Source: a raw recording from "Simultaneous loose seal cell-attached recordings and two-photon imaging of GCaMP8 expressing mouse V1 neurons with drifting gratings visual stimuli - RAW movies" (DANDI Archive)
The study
Layer 2/3 neurons of mouse primary visual cortex express a calcium sensor from an AAV (synapsin promoter). In lightly anaesthetized mice, cell bodies and neuropil are imaged while a loose-seal pipette records one neuron's action potentials, to ask how quickly and reliably sensor fluorescence reports them.

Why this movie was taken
It is one of many recordings made to test several sensors; it was not chosen for what it shows. jGCaMP8f brightens as calcium rises with firing. Depth is about 88 µm; the recorded putative pyramidal neuron lies about 42% from the left and 39% from the top of each panel. Top: fluorescence, fixed contrast. Bottom: dF/F against each pixel's 25th percentile in the clip, black -11.3%, white +50%. Acquired at 122 Hz, 20 raw frames averaged per frame (about 0.16 s), so faster changes are blurred; 201 frames, 0-32.8 s; 0.42 µm pixels. Lightly smoothed; no motion or bleaching correction. Full-field gratings (1 Hz) drift at 1.8-3.8 s (180°), 5.8-7.8 (225°), 9.8-11.8 (45°), 13.8-15.8 (135°), 17.8-19.8 (315°), 21.8-23.8 (135°), 25.8-27.8 (180°) and 29.8-31.8 (135°).

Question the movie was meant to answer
Does fluorescence change in the recorded neuron, other cells or neuropil, and does any change relate to the gratings or to recorded action potentials?

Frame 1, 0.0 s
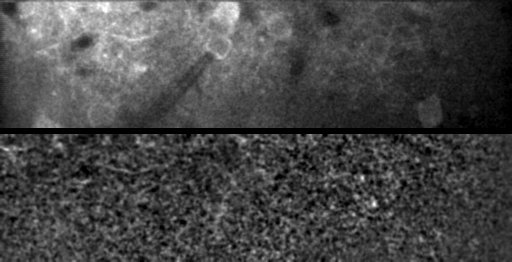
Layer 2/3 of mouse visual cortex is a mesh of pyramidal cells and interneurons embedded in neuropil, the axons and dendrites through which they exchange signals. When a neuron spikes, voltage-gated channels admit calcium, which binds jGCaMP8f and brightens it; pumps and buffers then clear the calcium within fractions of a second. Many V1 neurons prefer particular orientations or directions, so the coming gratings may drive some cells and leave others silent. The pipette, an unlabelled dark shaft meeting the recorded soma, reports that cell's spikes independently and detected none in this recording, so any brightening of this soma needs a source other than its own firing.

The recorded neuron is a ring with a dark centre, as expected when the sensor fills cytoplasm and is kept out of the nucleus. A brighter, more filled soma lies just beside it, and another filled cell sits far from the pipette; these could express more sensor or have it in their nuclei, so brightness alone does not mean activity. Dark gaps are probably vessels or unlabelled cells.

No grating is on yet, and the recorded soma shows no clear calcium rise. A thin curved neurite is slightly above its baseline along its length, perhaps from spontaneous calcium entry, though a small tissue shift could produce the same line.

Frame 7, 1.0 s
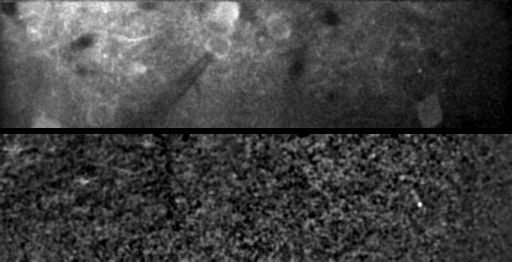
The recorded neuron is still without a clear calcium rise in the grey period before the first grating. Its ring and the filled soma beside it stay within the noise, in keeping with the pipette, which detected no spikes.

Activity instead looks confined to fine processes. Near the distant filled cell, a tiny spot brightens by 0.8 s and persists to 1.0 s, when a short thin segment leads into it. This is probably spontaneous calcium entry in a synaptic bouton, or in a spine and its dendrite. At the far edge on the pipette side, an oblique process brightens around 0.7 s and has largely faded by 1.0 s, as a brief transient would.

The curved neurite stays raised for most of the second, long for one spike's jGCaMP8f signal, which in cerebellar boutons half-decays in about 40 ms (PMC12045362). Paired dark and bright patches at a nearby gap, probably a vessel, make slight tissue displacement the likelier cause, though repeated firing remains possible.

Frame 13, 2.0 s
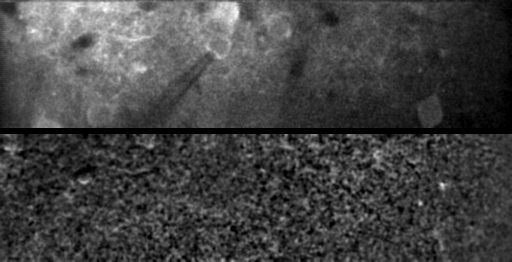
The first grating (180°) has been on for only about 0.2 s, and the recorded neuron has not visibly responded. Its ring and the filled soma beside it stay within the noise, and the neuropil shows no clear shared rise. V1 spikes usually follow a visual stimulus within about 0.1 s, so responses elsewhere could be only just beginning, but the pipette detected no spike from the recorded cell.

Near the distant filled cell, the tiny punctum stays bright through about 1.6 s and then weakens, while its attached segment is lost early. A single spike's jGCaMP8f signal should have decayed sooner, so this is probably a repeatedly active bouton or spine, or a bright punctum shifting slightly. A second, separate spot appears nearby at 2.0 s. It could be a driven axon, but one frame cannot link it to the grating. A spot on the pipette side at 1.5 s, before the grating, is gone by 1.6 s, showing that such brief flashes also occur without a stimulus.

The lasting paired signal at the vessel-like gap and the flickering edge of the distant cell support slight tissue movement.

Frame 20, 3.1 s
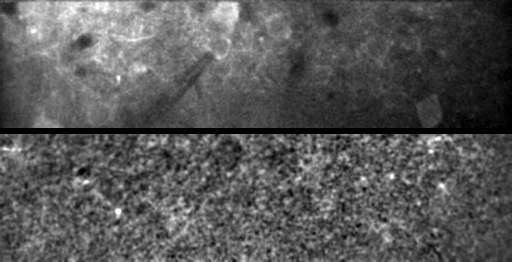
The first grating now brings calcium into the neuropil as a whole and into a few fine processes more strongly. Fluorescence climbs across the field from 2.1 s, about 0.3 s after onset, and is about 12% above its pre-grating level by 2.8 s, as expected when many axons and dendrites receive visual input together. In mouse V1, neuropil answers gratings more strongly and reliably than neighbouring somata, especially under light anaesthesia (PMC5519560).

On the pipette side, a punctum and the thin segment running toward the vessel-like gap brighten together at 2.1 s. Their shared start suggests one active neurite, probably an axon with a bouton or a dendrite with a spine. The segment has dimmed by about 3.0 s while the punctum persists, perhaps because it keeps firing or clears calcium more slowly.

Near the distant filled cell, the spot that appeared at 2.0 s nearly doubles in brightness by 2.1–2.5 s and then dims to about half that rise. It is not the punctum that was active in grey, which does not clearly strengthen, so this response looks visually driven.

The recorded soma brightens too, by about 8%, but no more than the neuropil around it. With no spikes detected, out-of-focus neuropil light probably accounts for this. One trial cannot establish direction tuning.

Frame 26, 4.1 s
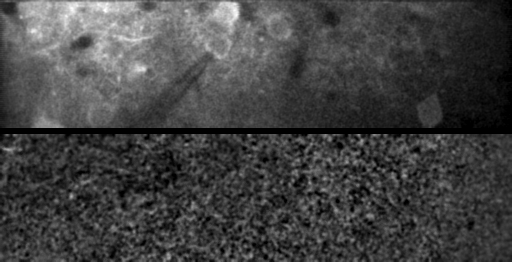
A neurite on the pipette side has a second, stronger burst of calcium entry during the first grating. Its punctum and thin segment brighten together by 3.3 s, then fade from 3.6 s and are nearly dark by 3.9 s. The spot near the distant filled cell does the same, dipping near 3.1 s and recovering at 3.4–3.6 s. Peaks about 1 s apart in two separate processes could reflect firing once per 1 Hz grating cycle, but two bursts cannot prove phase locking. The neurite's decay, which starts before the grating ends, fits calcium clearance after a short burst.

A process at the vessel-like gap that was quiet in the first cycle rises by about 70% at 3.3–3.4 s and fades with the neurite, so this spot is calcium entry even though the gap's lasting paired edges are displacement. Puncta nearer the distant cell also brighten, then mostly vanish by 3.9 s.

After grating offset, neuropil fluorescence falls back to its pre-grating level over about 0.5 s. Stray screen light would stop at once, so waning input and calcium clearance are likelier. The recorded soma falls with the neuropil and shows nothing beyond it; a spot at its margin at 3.3–3.4 s is probably an adjoining process.

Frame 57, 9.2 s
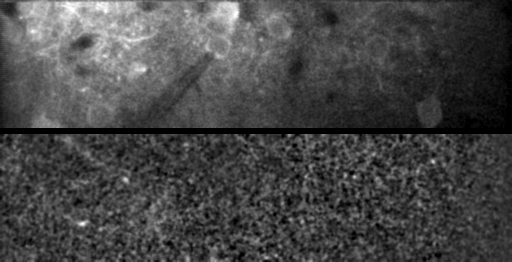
The second grating (225°) drives the pipette-side neurite again, in two bursts peaking at 6.2 and 7.2 s, about one grating cycle apart, so firing paced by the grating now looks more likely. The spot near the distant cell answers only weakly, so the two processes differ in preferred direction or in responsiveness. The distant filled cell brightens faintly over its whole outline at 5.9–6.1 s, just after onset, perhaps from a few spikes.

Other structures join late in this grating. A soma-sized patch beside the pipette shaft at the field's edge brightens by at least half at 6.9–7.2 s, and a ring-like soma at the far edge rises by about 30%, well above the neuropil. A punctum at the recorded soma's margin stays bright from 6.2 to 7.9 s, probably a driven bouton or spine.

The neuropil rises from about 0.3 s after onset to about 12% and takes over a second to subside. The same change appears over the pipette shaft, probably from out-of-focus tissue above and below it. The recorded soma follows the neuropil without exceeding it, as in the first grating.

At 8.7 and 9.2 s, without a grating, a new punctum with a faint process leading to it lights up on the pipette side, and another spot brightens beside them, probably spontaneous activity.

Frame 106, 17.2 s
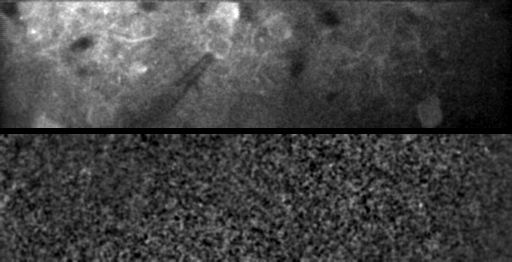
Different gratings now recruit different processes. At 45°, the pipette-side neurite gives one brief pulse, at 10.0 s, and a small punctum between the recorded neuron and the distant cell flashes at 10.3 and 11.3 s, one grating cycle apart.

At 135°, a compact spot in the same region but deeper toward the distant cell, silent at 45°, roughly doubles in brightness by 14.1 s, about 0.3 s after onset. A soma-sized diffuse glow surrounds it. Both last through the grating and fade by about 16.2 s, so this is probably a responsive dendrite or bouton beside an out-of-focus cell body. The distant filled cell brightens faintly in a single frame at 13.9 s, possibly a brief onset response.

The pipette-side neurite peaks at 14.6 s, is nearly dark at 15.1 s and returns at 15.6 s. The spacing of about 1 s strengthens the case for firing once per 1 Hz cycle. Just after offset, at 15.9 s, the curved neurite and a side branch light up along their whole length for one frame, as a backpropagating or local dendritic spike would do. Soma-sized flashes over the pipette shaft at 14.1, 15.3 and 15.9 s are too brief to assign, though an out-of-focus cell is possible.

The neuropil rises by about 6% in each grating and falls after it. The recorded soma only follows it.

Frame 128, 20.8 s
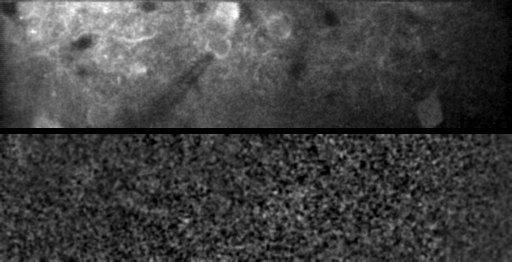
The fifth grating (315°) recruits different processes at different times. At 17.9 s, only about 0.1 s after onset, the curved neurite lights up along its length, with a side branch and an extension past the vessel-like gap, and has halved by the next frame. That branch-wide rise and quick decay suggest a dendrite carrying a backpropagating or local spike. The same event just after the previous grating ended, and this early start, make spontaneous firing possible. Part of the neurite and a neighbouring spot brighten again at 18.4–18.5 s. The distant filled cell also brightens by about 8% at 17.9–18.0 s, again just after onset.

From 18.0 s the 135° responder, the spot with its soma-sized glow, brightens again, nearly as strongly as before, and fades by about 20.2 s. Since 135° and 315° share an orientation, it may be orientation-tuned with little direction preference.

The pipette-side neurite, which fired in two bursts at 135°, gives only one faint pulse at 19.7 s. A spot near the curved neurite flashes at 17.7 s, before the grating, so brief spontaneous activity continues.

The neuropil rises by about 6% and subsides again, and the recorded soma rises with it by less than its surroundings.

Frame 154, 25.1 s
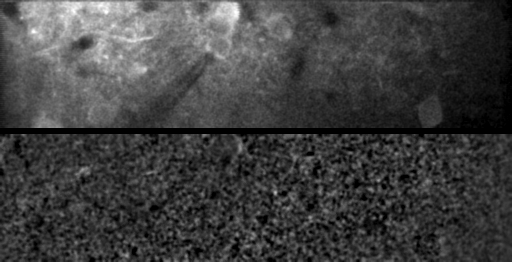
The second 135° grating brings back the calcium entry seen on the first, so these processes look visually driven. By 22.3 s, about 0.5 s after onset, the spot and soma-sized glow between the recorded neuron and the distant cell brighten, along with the pipette-side neurite's punctum and curved segment. The spot and glow dim partly at about 22.7 s, recover by 23.0 s and last until about 24.1 s, just after offset.

The neurite is sharper in time. It peaks at 22.5–22.6 s, is dark at 23.1 s and returns at half strength at 23.6 s, the same delays after onset (about 0.7 and 1.8 s) as on its earlier 135° trial. Firing locked to each passing bar, with jGCaMP8f clearing between bursts, is the likeliest explanation. The neurite also fired at 180° and 225°, so its tuning is broad.

A soma-sized patch over the pipette shaft flashes at 23.3 s, as during the earlier 135° grating. It lasts about one frame, so a brief response in a cell blurred by the shaft is possible but unproven.

The neuropil rises by about 6%, dips near 23.0 s and rises again, so some of its input may also follow the bars. The recorded soma does no more than its surroundings, and the spot beside it at 23.6 s is probably an adjoining process.

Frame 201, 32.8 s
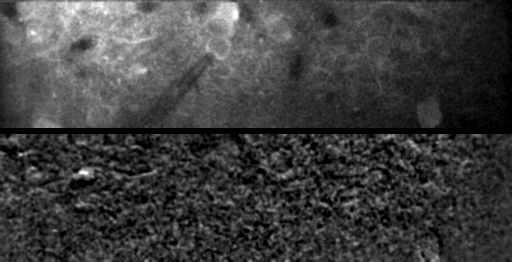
The second 180° grating drives the pipette-side neurite in two pulses, at 26.4 and 27.4 s, and reawakens the spot near the distant cell that answered 180° before. At least one more punctum active in the first 180° trial, between the recorded neuron and the distant cell, also returns, so inputs preferring this direction are probably shared among several processes. The 135° responder stays quiet. Just after offset, at 28.0 s, a long thin process at the far edge lights up along its length for one frame.

The third 135° grating again drives the responder, from 30.0 s, with a partial lull near 30.7 s, so orientation-selective drive is likely. The pipette-side neurite pulses once, at 30.5 s, and misses its second cycle. The distant filled cell brightens faintly at 30.0 s, as after several earlier onsets.

Farther out on the pipette side, a different punctum with a curved segment and a diffuse glow brightens from 28.4 s and strengthens until 29.7 s, then fades by about 31.3 s. It begins in grey, so it is probably sustained spontaneous firing.

Neuropil rises by only about 4%, and the recorded soma no more than that. The tissue jolts at 29.7 s and drifts by roughly 0.1–0.2 µm by the end, which explains the bright-dark pairs at the vessel-like gap and curved neurite.

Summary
Layer 2/3 neurons fire when their synaptic input is strong enough. Calcium then enters the cell, brightens jGCaMP8f and is cleared within fractions of a second. Here each grating raised the neuropil as a whole, while the strongest changes were in a few fine processes.

The pipette-side neurite brightens in paired pulses at about 2.5 and 3.4 s (180°), 6.2 and 7.2 s (225°), 14.6 and 15.6 s (135°), 22.5 and 23.6 s (135°), and 26.4 and 27.4 s (180°). Single pulses come at 10.0 s (45°) and 30.5 s (135°), with a faint one at 19.7 s (315°). It stays quiet in grey. A spot near the distant filled cell answered both 180° trials strongly and other directions weakly or not at all. A third responder, a spot with a soma-sized glow, answered all three 135° trials and 315°, and no others clearly. Some activity was spontaneous, as in puncta at 0.8–1.6 s and 8.7–9.2 s and in a process at the far edge from 28.4 s.

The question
Mostly answered. Neuropil rises about 0.3 s after every grating begins, by about 12% at first and 4% at the end, and usually subsides within about half a second of offset, though over a second after 225°. It rises and falls gradually, so neural input explains it better than screen light; the late drop from about 31 s coincides with tissue drift.

The recorded neuron fired no detected spikes in this clip. Its soma still brightened by up to about 10% during gratings, but no more than the surrounding neuropil, so out-of-focus neuropil light is the likely source. In mouse V1 such contamination of somata is substantial, and neuropil responses are strong under light anaesthesia (PMC5519560). How fluorescence reports this cell's spikes cannot be tested without spikes, and averaging makes single spikes hard to see.

Among other cells, a ring-like soma and a soma-sized patch brightened at 225°, near 7.2 s. The distant filled cell brightened by roughly 5–8% just after four of the eight onsets.

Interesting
1. The pipette-side neurite's paired pulses are 0.9–1.1 s apart, with the same delays after onset on both paired 135° trials. This suggests simple-cell-like firing, or input, that follows each bar. I am fairly confident of the locking. Changing the temporal frequency should change the spacing.

2. Neighbouring processes differ in preference: the neurite answers 135°, 180° and 225° but hardly 315°, the distant spot mainly 180°, and the third responder 135° and 315°. Confidence is moderate, because three directions were shown once and three never. Randomized repeats of all directions, and tracing each process to its soma, would test this.

3. Responses to repeated 180° shrink, in the neuropil, the neurite and the distant spot alike, and the neurite loses its second pulse on the third 135° trial. Adaptation or a change in brain state could explain this, as could slow drift out of focus. Confidence is low. Motion-corrected volumetric imaging, with a calcium-insensitive second fluorophore and varied rest intervals, could separate them.

4. The distant cell's brief onset signal (5.9, 13.9, 17.9 and 30.0 s) is near the noise but recurs at the same delay. Recording its spikes would show whether it fires at onset.

